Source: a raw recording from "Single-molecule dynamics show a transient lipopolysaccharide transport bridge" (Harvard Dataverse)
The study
The authors label one subunit of the machine (LptA, B, C, D or E), which carries LPS from the inner to the outer membrane, and film single molecules in bacteria (inferred to be live Escherichia coli). Fast movies are for tracking; slower ones, like this, are for spot lifetimes.

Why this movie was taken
It is one of several control recordings for cells carrying an arabinose-inducible LptC-LptA fusion protein. No arabinose was given here; companion movies show induced cells. Grey is fluorescently labelled LptB, the cytoplasmic ATPase of the inner-membrane complex (subunit inferred from strain numbers; tag and dye unknown). Single-channel TIRF lights only the cell side next to the coverslip; cell outlines are not shown. 150 frames, 0.50 s apart, 0 to 74.8 s, from a 200 s recording; no stimulus is recorded. The view is a spot-rich 30.7 µm square, 0.080 µm per pixel, lightly smoothed, with a static background subtracted and fixed contrast (brightest objects saturate); no bleach or drift correction. Spots can also vanish by bleaching, blinking or leaving the lit zone; some may be dye on the glass. Brightness and spot counts cannot be compared between movies.

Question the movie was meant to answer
How long do individual LptB spots last, and do they stay in place or move, when the fusion is not induced?

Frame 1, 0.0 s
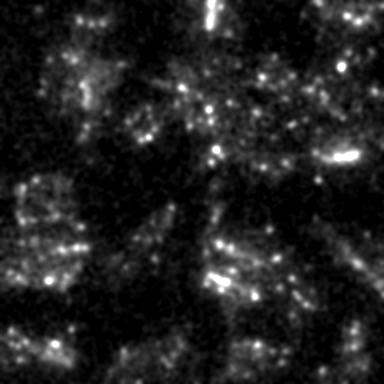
LptB is the cytoplasmic ATPase that powers LPS export in these bacteria. In the known pathway, an LptB dimer works beneath LptF and LptG, using ATP to pull LPS from the outer leaflet of the inner membrane and push it through LptC and a periplasmic LptA bridge to LptD/E in the outer membrane. Because a complete bridge ties the inner-membrane complex to a poorly mobile outer-membrane partner, bridged LptB should stay put, while unbridged LptB should diffuse. Spot persistence can therefore hint at how long bridges last, here without induced LptC-LptA fusion, so probably with LptC and LptA acting as separate proteins.

At the start, labelled LptB is spread over many cells as separate puncta on a fainter haze, often grouped into rod-sized patches or lines, as expected for membrane complexes on the illuminated cell side. The sharp puncta are probably slow or anchored complexes; the haze could be moving, out-of-focus or densely packed LptB. Puncta differ in brightness, perhaps because a dimer can carry two labels or complexes overlap. The few saturated, elongated bodies, such as the one at the close-up's upper edge, must hold many labels, and isolated spots may be dye on glass. One frame cannot yet separate anchored from mobile LptB.

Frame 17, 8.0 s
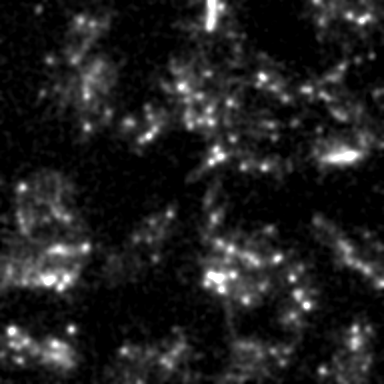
LptB is behaving as a mixed population: some complexes hold position for the full 8 s while others come and go within seconds. Several puncta, including the bright one in the upper central patch and the tight cluster at that patch's lower edge, stay within about 0.1-0.2 µm. Inner-membrane complexes diffusing freely at typical bacterial rates (roughly 0.01-0.1 µm²/s; PMC3485324) would usually wander several times farther, so these LptB are probably anchored, plausibly through an LptC-LptA bridge to the outer membrane. Crowding or dye on glass could also hold a spot still, and one molecule could replace another between frames.

Weaker puncta between them change from frame to frame, as expected for mobile LptB or brief stops. The brightest isolated spot at upper right drops sharply between 1.5 and 2 s, brightens again in place at about 5-6.5 s, then dims once more without disappearing. A longer-lived signal there is probably joined at times by a blinking dye or a second molecule passing close by, so a drop in brightness is not proof of bridge breakage.

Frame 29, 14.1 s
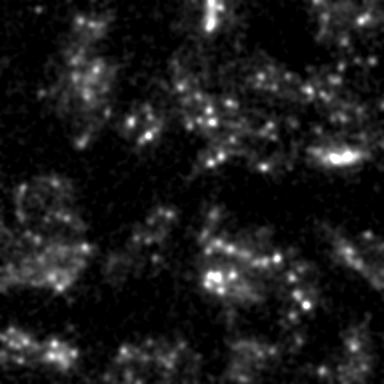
LptB still splits into long-held and short-lived spots, now with clear examples side by side. In the lower-left patch, two puncta at its right-hand margin keep their places for the full 6 s, while LptB between them re-forms a new pattern almost every second. Two strong signals there, a compact spot and a short bar, fade sharply between 8 and 9 s, and a bar-like signal returns near the upper punctum by 11 s. Such turnover fits mobile complexes stopping or crowding briefly, since bleaching cannot restore light, though blinking could.

In the tight cluster below the upper central patch, one LptB spot is lost while two neighbours stay put. Drift or focus loss would affect all three, so that molecule probably bleached or its complex let go. An isolated spot below the lower-left patch dims by 9 s, then flickers back weakly at 13 s in the same place, which suggests blinking. The held spots remain consistent with bridge anchoring but do not prove it.

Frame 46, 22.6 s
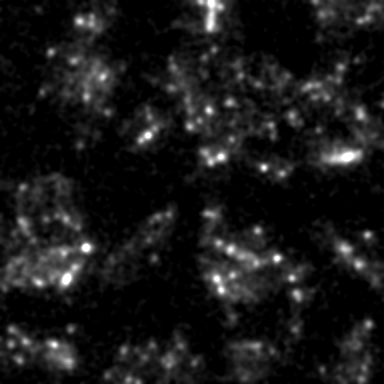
LptB keeps its two behaviours, and the held complexes now extend to more than 20 s. In the upper central patch and the cluster at its lower edge, several puncta stay within about 0.1-0.2 µm, although one dims at 19.6 s and recovers in place. That suggests blinking, or exchange of molecules at one site, so a dim frame need not end a bound period.

Arrival is visible too: at 15.6 s an LptB spot appears at full strength from one frame to the next, just above the row in the lower central patch, and stays within about 0.1 µm through 22.6 s. This could be a mobile complex being captured, perhaps by completing a bridge, or a dye switching on. A less settled LptB signal appears near 18 s about 1.2-1.5 µm from a held one below the upper central patch, drops out at 19.1 s and returns about 0.3 µm away, more like a loosely confined complex or successive visitors. In the lower-right chain, the brightest spot vanishes between 19.1 and 19.6 s while neighbours stay, meaning local bleaching or release, not focus loss.

The lower-left patch remains restless, with marginal flares at 19.6 and 22.6 s. Its lower right-hand punctum holds until about 16 s and is gone by 17 s; the 22.6 s flare, roughly 0.8 µm away, is probably another molecule.

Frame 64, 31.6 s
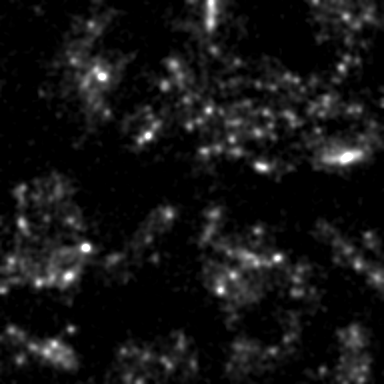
LptB stays divided into held and roaming complexes, with some positions now occupied for over 30 s. The upper central punctum and the upper right-hand one of the lower-left patch barely shift, although the first flares at 24.1 s and then dims in place. Bridges this long-lived are plausible without induced fusion, but blinking, exchange at one site or dye on glass remain open.

The unsettled LptB signal beside the held complex below the upper central patch smears toward it at 24.1 s and is almost gone at 25.6 s. Signal returns about 1.1 µm away at 27.1 s and 0.8 µm at 30.1 s, then leaves one brighter, elongated spot. This fits a mobile complex, or successive ones, passing a held one.

In the separate tight cluster at that patch's lower edge, two LptB spots in place since the first second vanish, one just before 23.1 s and the other after 24.1 s, while a weaker neighbour remains. Two puncta in the lower central patch fade by 28.6 s. Nearby puncta persist, so these losses are local bleaching or release after holds of more than 20 s. The isolated spot below the lower-left patch brightens from about 24 s and stays bright, though unsteady, in place; after its earlier dimming, this again suggests blinking.

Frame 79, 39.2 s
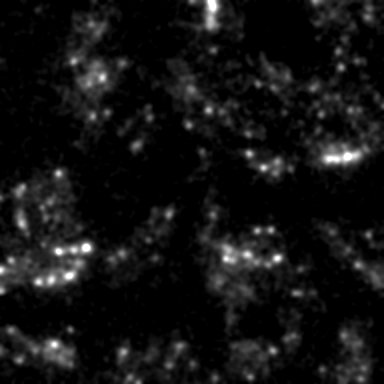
LptB keeps exchanging around a few held complexes, and anchoring on a scale of seconds is now clearer. Beside a held LptB in the lower central patch, a second signal emerges about 1.1 µm away as a faint smear at 33-34 s, becomes distinct by 35.1 s and stays there through 39.2 s. A freely diffusing inner-membrane complex would probably have wandered off, so this may be a newly anchored complex, perhaps one that completed a bridge; a dye recovering from a dark state is the alternative.

Release or bleaching is just as local. Lower in the same patch, LptB in place since the start vanishes at about 32 s, and a neighbour held since about 3 s follows a second later, ending two holds of roughly 30 s. In the small group beside the upper central patch, the bright LptB dims at 36.6 s and is lost with its companion by 38.2 s; a weaker signal then appears nearby.

The upper central and upper right-hand lower-left puncta still hold at 39 s. Beside the latter, two more LptB spots brighten within the final second, too recently to call bound. The upper central patch also has fewer puncta, which bleaching or redistribution could explain.

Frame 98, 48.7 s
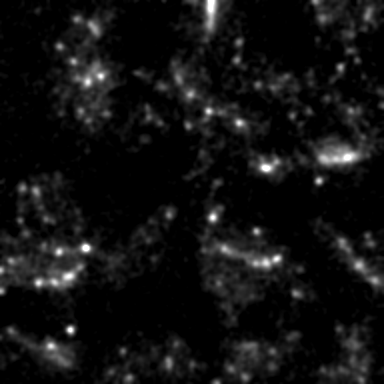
LptB now gives a spot lifetime with both ends visible. The complex suggested to have anchored in the lower central patch, distinct from about 35 s, holds its place at nearly full strength to 43.2 s and is almost dark at 43.7 s, while its neighbour 1.1 µm away remains. A weaker signal flickers back near the same place at 44.7-45.2 s and is gone by 45.7 s. That is a dwell of roughly 8-9 s, or 10-11 s if the return is the same molecule, perhaps a bridge forming and then breaking, though bleaching or a blinking dye could end it too.

In the row below, LptB at one end stays put throughout as signal beside it fades, smears and re-forms by 48.7 s, fitting mobile complexes passing a held one. The upper central and upper right-hand lower-left puncta remain occupied near 49 s. Of the two LptB spots that had just brightened beside the latter, one is lost by 40.7 s; the other dims and recovers in place.

Blinking clearly complicates such timings: the isolated spot below the lower-left patch brightens, fades and brightens again without moving.

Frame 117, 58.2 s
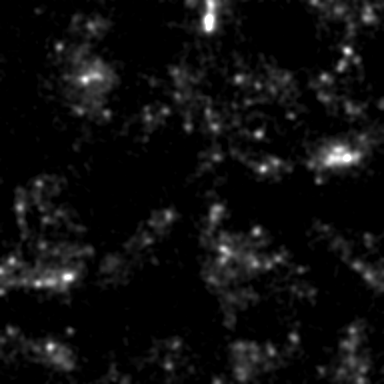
LptB at two of the longest-held sites now loses signal in steps. At the end of the lower central row, a spot steady since the start loses at least about half its light between 50.7 and 51.2 s, and the remainder then holds steadily about 0.2 µm to one side. That shift suggests two neighbouring LptB complexes, one of which bleached or left, rather than two labels on one dimer. The upper right-hand punctum of the lower-left patch drops at the same moment, stays in place to 57.2 s and has nearly merged with the haze at 58.2 s, with little displacement: several labels bleaching or leaving in turn. Neighbouring held spots do not dim then, so focus loss is unlikely. Occupancy beyond 50 s therefore need not be one molecule's bridge lifetime. The isolated spot below that patch likewise falls to a remnant between 53.2 and 55.2 s.

In the lower central patch, one LptB punctum above the row stays put throughout; a bright signal appears within the row at 56.7 s but is gone by 58.2 s, fitting a brief stop or crowding. Below the upper central patch, a long-held LptB stays nearly fixed while signal beside it flares at 50.2 s and fades by 51.7 s. About 2.6 µm above it, new LptB appears at 56.7 s and persists at 58.2 s, too briefly to call captured.

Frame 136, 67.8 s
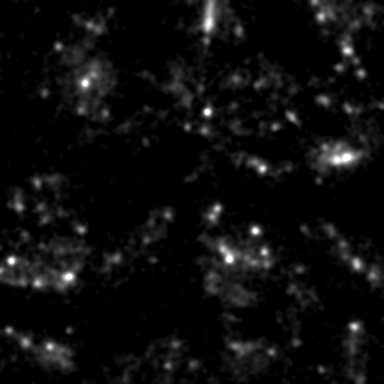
LptB again shows both holding and turnover. In the cluster below the upper central patch, the long-held complex stays within about 0.1-0.2 µm for the full 9.6 s while signal on either side comes, goes or fades, consistent with a bridged complex among mobile or blinking ones. The LptB that appeared about 2.6 µm above it is almost gone by 59.7 s, so it was only a brief visitor, or bleached.

In the lower central patch, the separate held punctum persists. At the end of the row beneath, the remaining half of the long-held signal disappears between 66.8 and 67.3 s, about 16 s after its partner. Elsewhere in the row, a bright signal at 63.3 s is gone by 64.3 s, when another lights up nearly 2 µm away and holds to 67.8 s. One complex may have jumped and stopped, but two separate molecules fit equally well. Just above that patch, a second LptB lights up at 58-59 s about 0.9 µm from an older held one, and both keep their places to 67.8 s, suggesting neighbouring anchored complexes.

The upper right-hand lower-left site stays dark, favouring bleaching or departure over a short blink.

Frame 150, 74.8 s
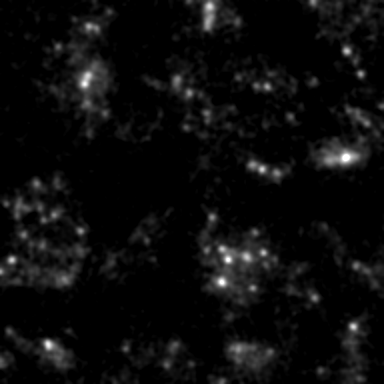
LptB in the lower central patch now shows several held complexes around a more mobile one. Three puncta in the row keep within about 0.1 µm for all 7 s, while signal between two of them appears at 72.3 s, blurs, and lies about 0.4 µm away at 74.8 s, fitting a passing complex or a replacement. Beneath the row, LptB flares at 71.3 s; part vanishes by 72.3 s, but one spot persists in place to 74.8 s, possibly newly anchored.

The pair above the patch loses its newer member after 70.8 s: roughly 12 s of holding with both ends visible, ended by release, bleaching or blinking. The separate held LptB flares at 67.8-68.3 s and again at 69.8 s, returning to its former level each time, so it gains a passing neighbour or blinks rather than losing a label. Two sites occupied since the start now fail: the upper central one dims sharply at about 72 s and then shares its place with a second dim signal, and the isolated upper-right one vanishes by 73.3 s. The central complex in the cluster below the upper central patch still holds.

Uninduced cells thus show both fleeting and persistent LptB, with holds from seconds to tens of seconds, but these movies alone cannot equate spot lifetime with bridge lifetime.

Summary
LptB is the cytoplasmic ATPase that, in the known pathway, drives LPS from the inner membrane through LptC and an LptA bridge to the outer membrane. Bridged LptB should be nearly immobile, and unbridged LptB should diffuse.

From 0 s LptB appeared as puncta on a haze, and by 8 s it had separated into held and changeable signals. A punctum below the upper central patch stayed occupied for all 75 s. The upper central punctum lasted to about 72 s, with dimming and recovery, and the isolated upper-right one to about 73 s. The lower central row-end signal lost light in two steps, at 51 and 67 s, and the upper right-hand lower-left punctum did so at 51 and 57-58 s. Other LptB arrived: one lower central spot switched on at 15.6 s and was still there at the end, another was distinct from about 35 to 43 s, and one member of a pair lasted from 58-59 to about 71 s. Some sites dimmed and recovered in place, suggesting blinking or exchange. Total LptB signal fell to about a third over the movie, as expected from bleaching, although LptB could also have redistributed.

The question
Partly answered. Without induced fusion, some LptB changes between frames 0.5-1.5 s apart, some holds about 8-12 s, and some sites stay occupied for tens of seconds. Of 125 bright puncta present at the start, about 82 were still followed at 5 s, 68 at 10 s, 45 at 20 s, 17 at 50 s and 10 at 70 s, bridging gaps up to 1 s. The clearest two-ended holds last about 8-9 s (35 to 43 s) and about 12 s (58-59 to 71 s).

Held LptB generally stays within 0.1-0.2 µm over several seconds; much of the later displacement is a shared shift of about 0.15 µm after 50 s. Movement is less certain: smears and reappearances suggest mobile complexes, but crowding prevents reliable linking. Bleaching, blinking, multiple labels and exchange prevent a true lifetime distribution. This movie alone also cannot show whether the fusion changes anything.

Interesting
1. LptB sites are reused. The 35-43 s hold lies about 0.13 µm from a position occupied from 0 to 11 s. More generally, 61 of 221 spots appearing after 10 s lit up within 0.2 µm of where another had ended at least 4 s earlier, against about 8 (at most 23) when positions were displaced by 0.6-1 µm. The reuse is clear; its cause is not. Long dye dark states could explain it, or recapture at fixed outer-membrane partners: LptD forms islands and outer-membrane proteins barely diffuse (PMC11912417). Test with two-colour LptB-LptD imaging and a dye that does not blink.

2. LptB sometimes forms rows. At 39.2 s the lower-left patch has two roughly parallel rows, with puncta about 1-1.5 µm apart, though one member lasts only about 1 s. They could follow cell edges or organised export sites. The pattern is clear, its cause uncertain. Test with cell outlines and an unrelated membrane protein.

3. One long-held signal may be two neighbouring complexes. When the row-end signal lost at least about half its light at 51 s, its centre shifted by nearly 0.2 µm; two labels on one LptB dimer would lie far too close to cause this. Clustered export sites could place complexes so near each other; chance overlap could too. Moderate confidence. Test with sparser labelling and step counting below saturation.

